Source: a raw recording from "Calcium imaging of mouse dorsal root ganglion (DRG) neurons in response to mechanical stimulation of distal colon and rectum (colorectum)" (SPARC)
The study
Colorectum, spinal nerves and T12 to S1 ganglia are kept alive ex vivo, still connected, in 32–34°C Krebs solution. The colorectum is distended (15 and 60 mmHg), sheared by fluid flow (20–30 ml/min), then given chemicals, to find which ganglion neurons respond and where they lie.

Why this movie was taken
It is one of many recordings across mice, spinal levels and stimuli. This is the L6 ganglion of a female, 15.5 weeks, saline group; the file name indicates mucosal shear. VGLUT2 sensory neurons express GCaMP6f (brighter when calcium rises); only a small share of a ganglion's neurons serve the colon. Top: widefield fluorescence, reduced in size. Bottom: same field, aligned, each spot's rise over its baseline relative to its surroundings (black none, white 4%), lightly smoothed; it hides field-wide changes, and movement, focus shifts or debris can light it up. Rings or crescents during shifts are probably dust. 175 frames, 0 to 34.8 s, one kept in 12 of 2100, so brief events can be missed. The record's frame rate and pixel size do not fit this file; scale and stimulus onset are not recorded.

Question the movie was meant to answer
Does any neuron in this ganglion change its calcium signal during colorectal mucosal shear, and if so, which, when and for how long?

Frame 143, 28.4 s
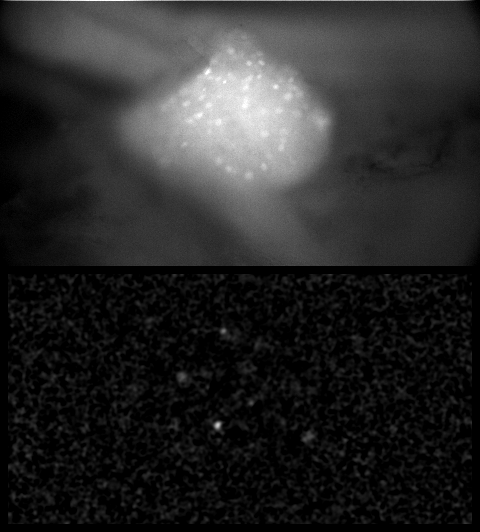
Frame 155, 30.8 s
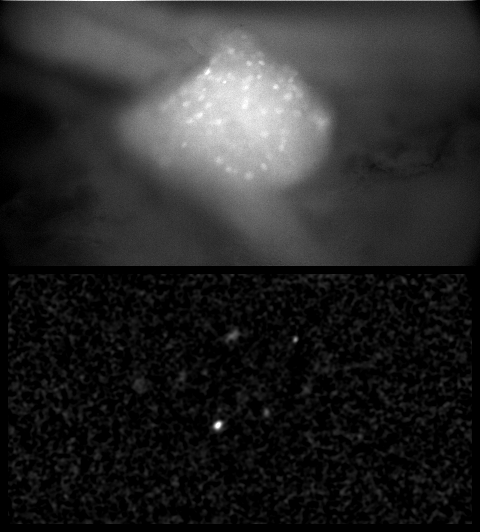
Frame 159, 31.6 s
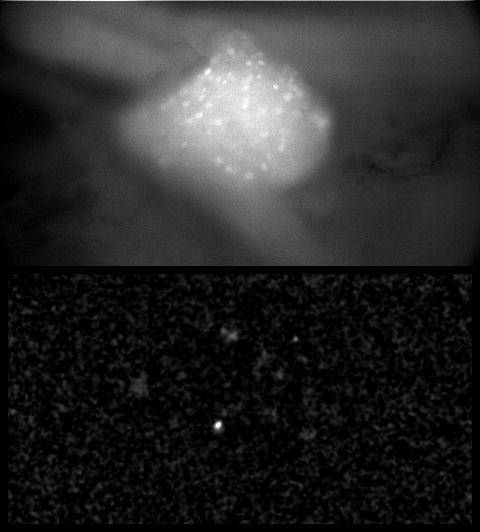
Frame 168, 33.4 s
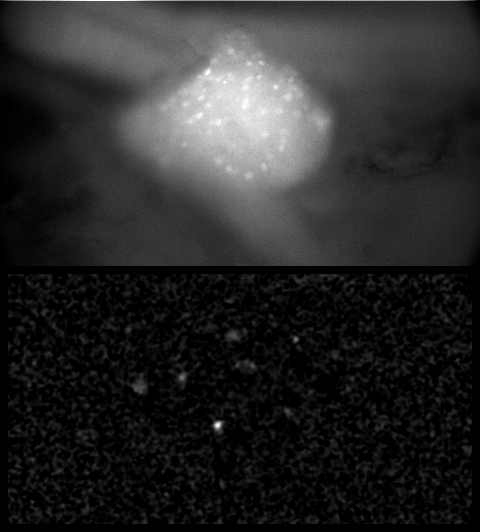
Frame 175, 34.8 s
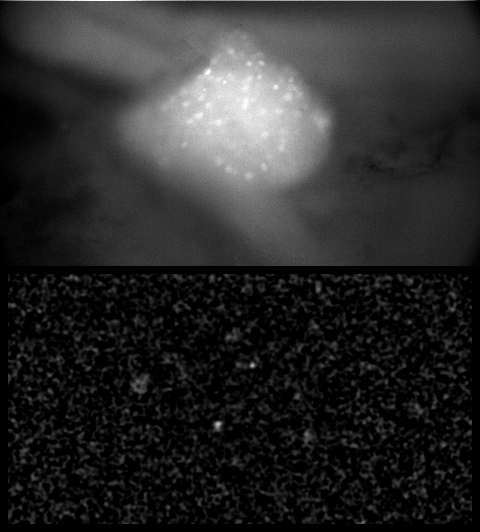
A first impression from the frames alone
A neuron switches on just after probable flow end and stays raised: possible off-response. Seen: this cell is flat until about 27.2 s, 0.6-0.8 s after the second whole-field step. It then rises, holds a plateau at 28.4-29.2 s, climbs again to about 31 s and is still raised at 34.8 s. It gives the strongest late signal, coincides with a cell body, and its neighbours on the same margin do not brighten. Established: one spike fades in 1-2 s in this kind of preparation, so a rise of more than 7 s needs continued firing or slow calcium release. Inference: an afferent could be excited by removal of flow, by gut refilling or contraction afterwards, or by recovery from inhibition. The two-stage rise might be a second burst or accelerating spikes. It was not raised at the matching time in two other shear recordings, so coincidence remains a strong alternative.

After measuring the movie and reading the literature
Late neuron signal probably not a flow-off response
One probable nerve cell beside a visible neuron brightened within about a second of the tissue shifting back at the presumed end of flow in one of three shear recordings; probably the same spot also lit up before presumed flow began in another, so ongoing activity fits better than a response to flow stopping, though this is not settled.

The late brightening at the lower margin of this L6 ganglion is a real fluorescence event, seen at one source in one movie. The decisive tests, logged valve times and repeated flow ends in one focal plane, cannot be run here, so its cause is open.

The spot is quiet for 27 s, begins at 26.9-27.4 s, pauses near 6%, peaks near 9% at 30-32 s and has fallen to about 5% by the end. The tissue steps back at 26.4 s. Steps lie 22.0, 21.8 and 22.0 s apart in the three shear movies, as a program-controlled valve would give; that they mark flow is inference, and lyr3_3 has an extra step at 1.8 s.

Movement is an unlikely source. The change is one-signed, neighbours stay registered, and the spot was flat at the same displaced position in the first 4 s. It survives measurement on frames that were never resampled. Keeping one frame in 12 could not create it, but may hide spikes, so its two stages should not be read as bursts. The first reader misplaced it: the source lies about 3 pixels from the visible cell, and a two-component fit gives all of the rise to that hidden source. It is most simply a dim overlapping neuron, seen to half-decay rather than staying on.

The off-response reading is weak. The source rises after the off-step in 1 of 3 shear movies. In another, lyr2_3, probably the same source lights up at 0.4 s and fades by 3 s, before the first step at 4.8 s; ordinary cells do not rise then, so this is not a start-up flash. It is silent in three distension movies. The early event is smaller, shorter and narrower, so identity is inferred from position.

Timing does not wholly favour coincidence. In the main movie 3 of 10 onset events fall within 2 s of the off-step, against 0.5 expected, and only 5% of windows hold as many; two of the three are weak. Over all three shear movies it is 4 of 41, with about 2.1 expected. I therefore put intermittent ongoing activity at about 65% and an unreliable response to flow offset, recoil or refilling at about 27%. Different focal planes may also have hidden repeats.

The method paper reports responses during stimulation and single-spike transients of about 1.3 s, with nothing found on offset discharge. A sister paper reports summation above 0.5 Hz, which would fit repeated firing. Spontaneous DRG calcium activity is already established in pain models (PMC11017743). What remains new is one more example, of unproved cause.

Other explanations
1. True but unreliable off-response, or a response to tissue recoil, refilling or gut contraction after flow: about 27%. For: onset 0.3-1.0 s after the step; largest late signal; 3 of 10 onsets in this movie follow the off-step. Against: absent in 2 of 3 shear movies; probably the same source active before flow in one.
2. Delayed response to flow itself: about 4%. Against: flat for all 22 s between steps.
3. Local depth shift, motion or dust: about 2%. Against: rise builds over 4 s after the step, one-signed, neighbours unchanged, absent at the same displacement in 0-4 s, present without resampling. A very local depth change cannot be excluded in widefield.
4. Non-neuronal signal or unhealthy-cell calcium drift: about 2%. Against: VGLUT2-Cre drives the sensor and the trace decays; not directly tested.

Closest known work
Nearest opened: PMC11017743 (by keyword): spontaneous calcium activity in mouse L4 DRG neurons in vivo in inflammatory pain models, GCaMP6s. Same kind of event; different ganglion, preparation and condition. Left as new: only one further example, in an ex vivo L6 ganglion of a saline mouse, with unproved cause.
PMC7991386 (opened): same laboratory and preparation; reports responses during shear, and in the passages read nothing on activity after flow ends. PMC6513768 (opened by keyword): L6 colorectal afferents by GCaMP6f; signals return to baseline in 1-2 s and sum above 0.5 Hz, which fits a several-second rise as repeated firing; no off-response in the passages read.
Four searches on off-responses, afferent discharge or shear returned no flow-offset response of colorectal afferents in their top titles and abstracts; that is not proof of absence. PMC3791392 and PMC6288476 were seen but not opened.

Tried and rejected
Resampling, motion, focus, dust, saturation, start-up flash and repeated-frame explanations were tested and found unlikely. My first ROI, centred on the visible cell, suggested a repeat in distension movie lyr3_2; centroid fits showed a different source 5 px away with its own slow 12% rise, so that repeat was rejected. An automatic baseline centroid in a check locked onto a neighbouring cell and was replaced by the fit in a check. The event list in a check mixes cells with tissue-edge artefacts in distension movies and was used only qualitatively; a check supplies a rough chance rate for the shear movies, with a threshold I chose, small counts and some weak events of uncertain origin.

